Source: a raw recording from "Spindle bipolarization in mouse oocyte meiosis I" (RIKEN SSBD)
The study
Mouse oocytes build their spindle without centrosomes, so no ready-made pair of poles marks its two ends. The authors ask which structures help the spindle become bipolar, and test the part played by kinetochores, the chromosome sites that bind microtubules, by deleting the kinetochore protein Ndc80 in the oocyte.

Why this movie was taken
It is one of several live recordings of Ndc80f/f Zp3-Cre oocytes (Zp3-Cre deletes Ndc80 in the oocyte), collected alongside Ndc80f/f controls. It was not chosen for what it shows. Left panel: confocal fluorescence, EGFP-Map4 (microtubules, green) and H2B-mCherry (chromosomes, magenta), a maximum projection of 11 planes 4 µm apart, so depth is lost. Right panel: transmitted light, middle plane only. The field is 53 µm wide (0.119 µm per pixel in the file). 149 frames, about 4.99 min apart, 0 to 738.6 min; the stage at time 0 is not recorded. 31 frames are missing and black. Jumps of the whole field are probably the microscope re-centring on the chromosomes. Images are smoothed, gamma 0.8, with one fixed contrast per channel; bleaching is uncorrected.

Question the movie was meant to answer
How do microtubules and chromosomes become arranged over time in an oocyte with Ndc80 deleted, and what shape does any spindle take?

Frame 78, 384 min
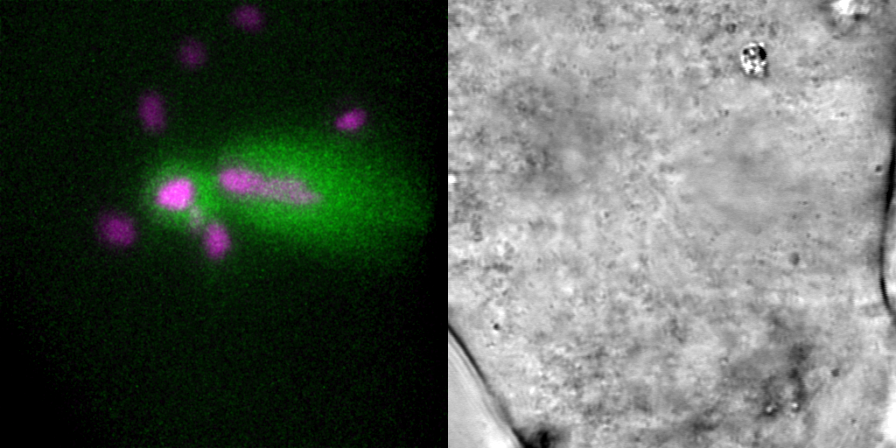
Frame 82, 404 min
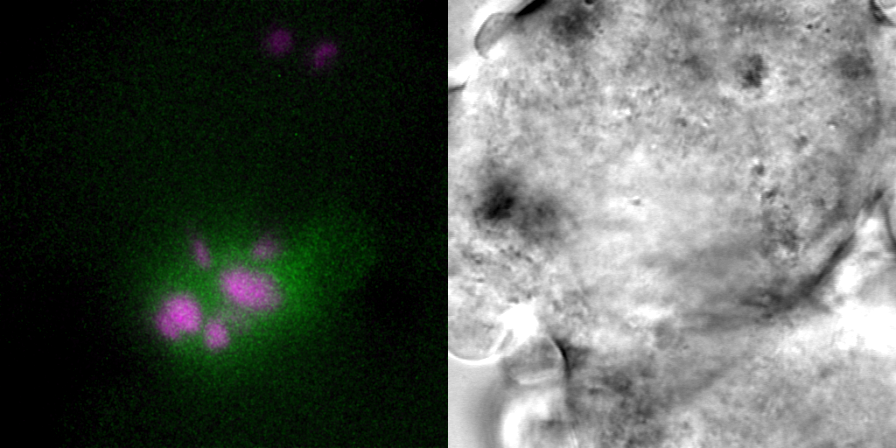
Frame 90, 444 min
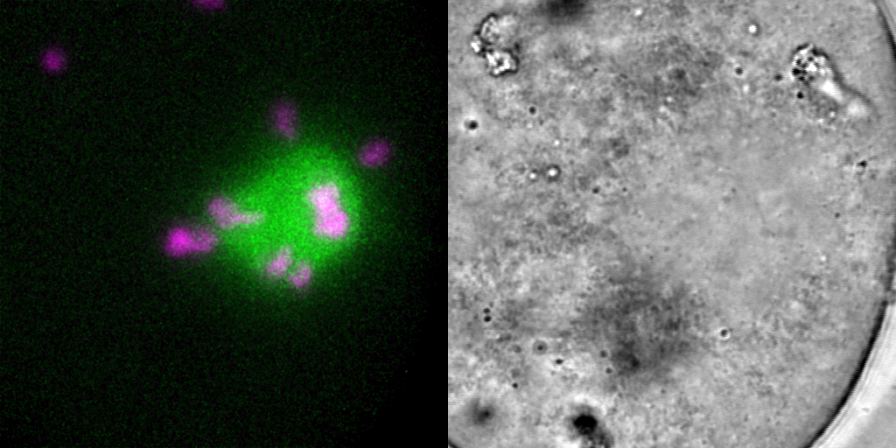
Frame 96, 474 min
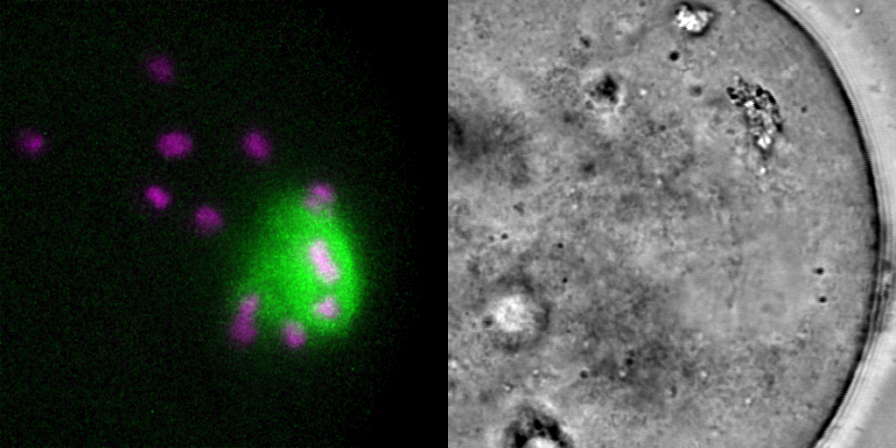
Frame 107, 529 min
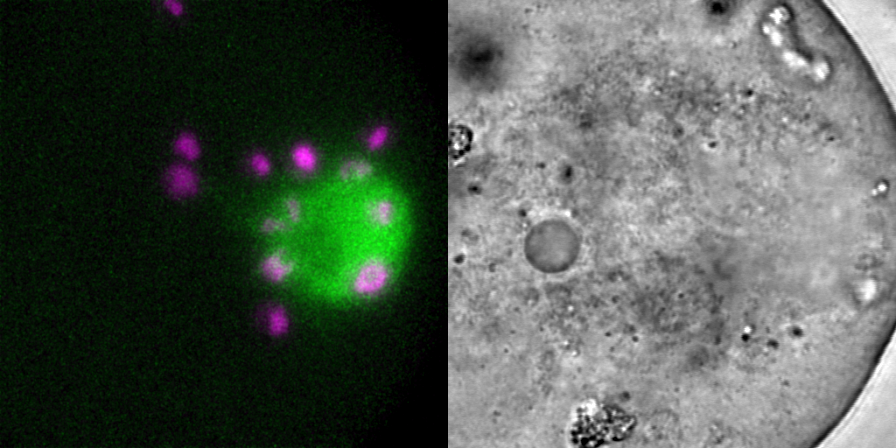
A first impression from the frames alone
Oocyte-spanning cleft without segregation, then a smooth margin and a new microtubule mass. Seen: stepwise indentation, a boundary spanning the oocyte between opposing notches with blebs, no separation into two chromosome sets, then by 419 min a smooth margin of broad curvature and rising Map4. Inference: cytokinesis may have been attempted and regressed, or a smaller lobe may have been cut off out of view. Regression would return unsegregated chromosomes to one cytoplasm. A second Ndc80-deleted oocyte in the dataset also furrows into lobes, so it may be a feature of the genotype.

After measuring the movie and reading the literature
A deep cleft forms, then the egg re-rounds
In one recorded mouse egg cell lacking the chromosome protein Ndc80, a deep cleft formed without parting the chromosomes into two visible groups, was never seen to close, and smoothed away within about an hour, after which one cell of about the earlier size built its next spindle.

What cannot be tested comes first: the field does not cover the whole oocyte, there is no membrane marker, chromosomes cannot be counted, and only two Ndc80-deleted oocytes pass through anaphase I. In the second, the furrow did not regress, so regression is 1 of 2.

An oocyte leaving meiosis I normally pinches off a small polar body with one of two chromosome sets. The one control that divided does so: two sets part by frame 102 and H2B signal splits 4102 into 2045 and 2289.

This oocyte does something else. At 364-374 min its margin flattens, and at 389-394 min opposing notches appear with blebs. A dark boundary then crosses the field beside, not between, the chromosome clusters. EGFP background continues on both sides, so this is one cell. The narrowest neck in the projection is about 39 µm at frame 79, 25.5 at 81 and 29 at 82, though a stricter threshold gives 16.6 at 81. It was not seen to close; overlapping lobes in the projection could hide closure. The left notch has left the outline by frames 84-85, a right notch with a microtubule spike lasts to about 434 min, and the margin is smooth by frame 91.

Regression or division? Margin radius is 35.3 µm in the earliest and latest windows, against about 28 expected for equal halves. Intermediate windows vary from 31 to 42 µm, so a lobe up to about 20% of volume is not firmly excluded. In-field H2B does not halve across the event, but it drifts as much without division, so this is weak. I hold regression of the main furrow at 0.75.

The "new microtubule mass" is the old one: it shrinks and dims, then brightens (Map4 99.5th percentile 0.49, 0.32, 0.86) and becomes the MII spindle.

The source covers most of this. It reports aberrant anaphase I with securin loss, nondisjunction and later bipolar MII spindles, and defines anaphase by shrinkage of the microtubule mass followed by cytokinesis. It reports failed cytokinesis after Prc1 RNAi; the passages read do not report it after Ndc80 deletion. Supplements were unavailable.

Furrow regression in mouse meiosis I is known, in 7.5% of controls in one study (PMC3256179), so one oocyte cannot tie it to genotype. Abnormal furrowing is seen in 2 of 2 mutants and 0 of 1 dividing control. Mis12-deleted oocytes, which can form bipolar spindles, extrude polar bodies (PMC13336412); a role for lost bipolarity or midzone order is therefore a guess worth testing, not a result. Scoring furrow outcome in many deleted and control oocytes, with a membrane dye, would settle it.

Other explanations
1. Unequal division with a small or medium lobe cut off out of view or hidden by projection: 0.2. For: L18 kept lobes; the field is smaller than the cell; neck width depends on threshold (16.6 µm at threshold 7). Against: similar radius before and after, and the outline healed on both sides. An equal split is disfavoured by 35.3 versus about 28 µm; a lobe up to about 20% is not. 
2. Neighbouring cell, focus or stage-jump artefact: 0.02. Against: notches grow over successive frames and this oocyte's own EGFP outline indents and heals. 
3. Cortical contraction or blebbing from damage, not cytokinesis: 0.03. For: large blebs. Against: it coincides with anaphase-like spindle shrinkage, and an MII spindle forms afterwards. 
On cause, separately: sporadic regression unrelated to genotype, about 0.5. For: 7.5% of control mouse oocytes regressed their furrow in another study, and regression is 1 of 2 here. Against: both mutants furrow abnormally and the one dividing control does not.

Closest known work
Nearest opened: PMC3256179 (passages): furrow regression giving one-cell oocytes in mouse meiosis I, in 7.5% of controls and 17-22% after raised cAMP, at similar rates for normal and misplaced furrows. Same event; differs in cause. Left as new: only that it is seen in one Ndc80-deleted oocyte. 
PMC7253481 (opened, passages): same oocytes; aberrant anaphase followed by cytokinesis, nondisjunction, and cytokinesis failure after Prc1 RNAi. Differs: no furrow regression described for Ndc80 deletion in the passages read. 
PMC13336412 (opened, passages): Mis12-deleted mouse oocytes can form a bipolar spindle, segregate chromosomes abnormally and extrude a polar body. Differs: cytokinesis succeeds. 
PMC5268449 (opened, passages): Kif4 knock-down enlarges polar bodies; its authors conclude Kif4 is not essential for cytokinesis. 
PMC7341875 (abstract only): long spindles with slow midzones induce furrows deep in the oocyte. 
PMC7571700 (abstract only): C. elegans; bipolarity and segregation not required for the polar-body ring in klp-18 mutants, which speaks against bipolarity being generally needed. 
PMC3659288 (abstract only): Hec1 depletion in mouse oocytes; G2-M and early spindle effects.

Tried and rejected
The first local-contrast margin segmentation returned R=26.2 µm in nearly every frame, which is the image frame itself; discarded. The second ridge-and-circle fit often caught vesicles; discarded. The third fit used arcs of at least 50 degrees; most late fits lie on the margin but some are bad (f53, f35), and window medians range from 31.4 to 41.5 µm. Exact chromosome number not obtained: objects overlap and leave the field. H2B totals drift roughly two-fold within MI and rise late, so they cannot give ploidy and only weakly argue against loss. Neck width at threshold 7 is noise-limited but is reported. Not run: whole-cell volume, chromosome count, larger sample; the data do not allow them.

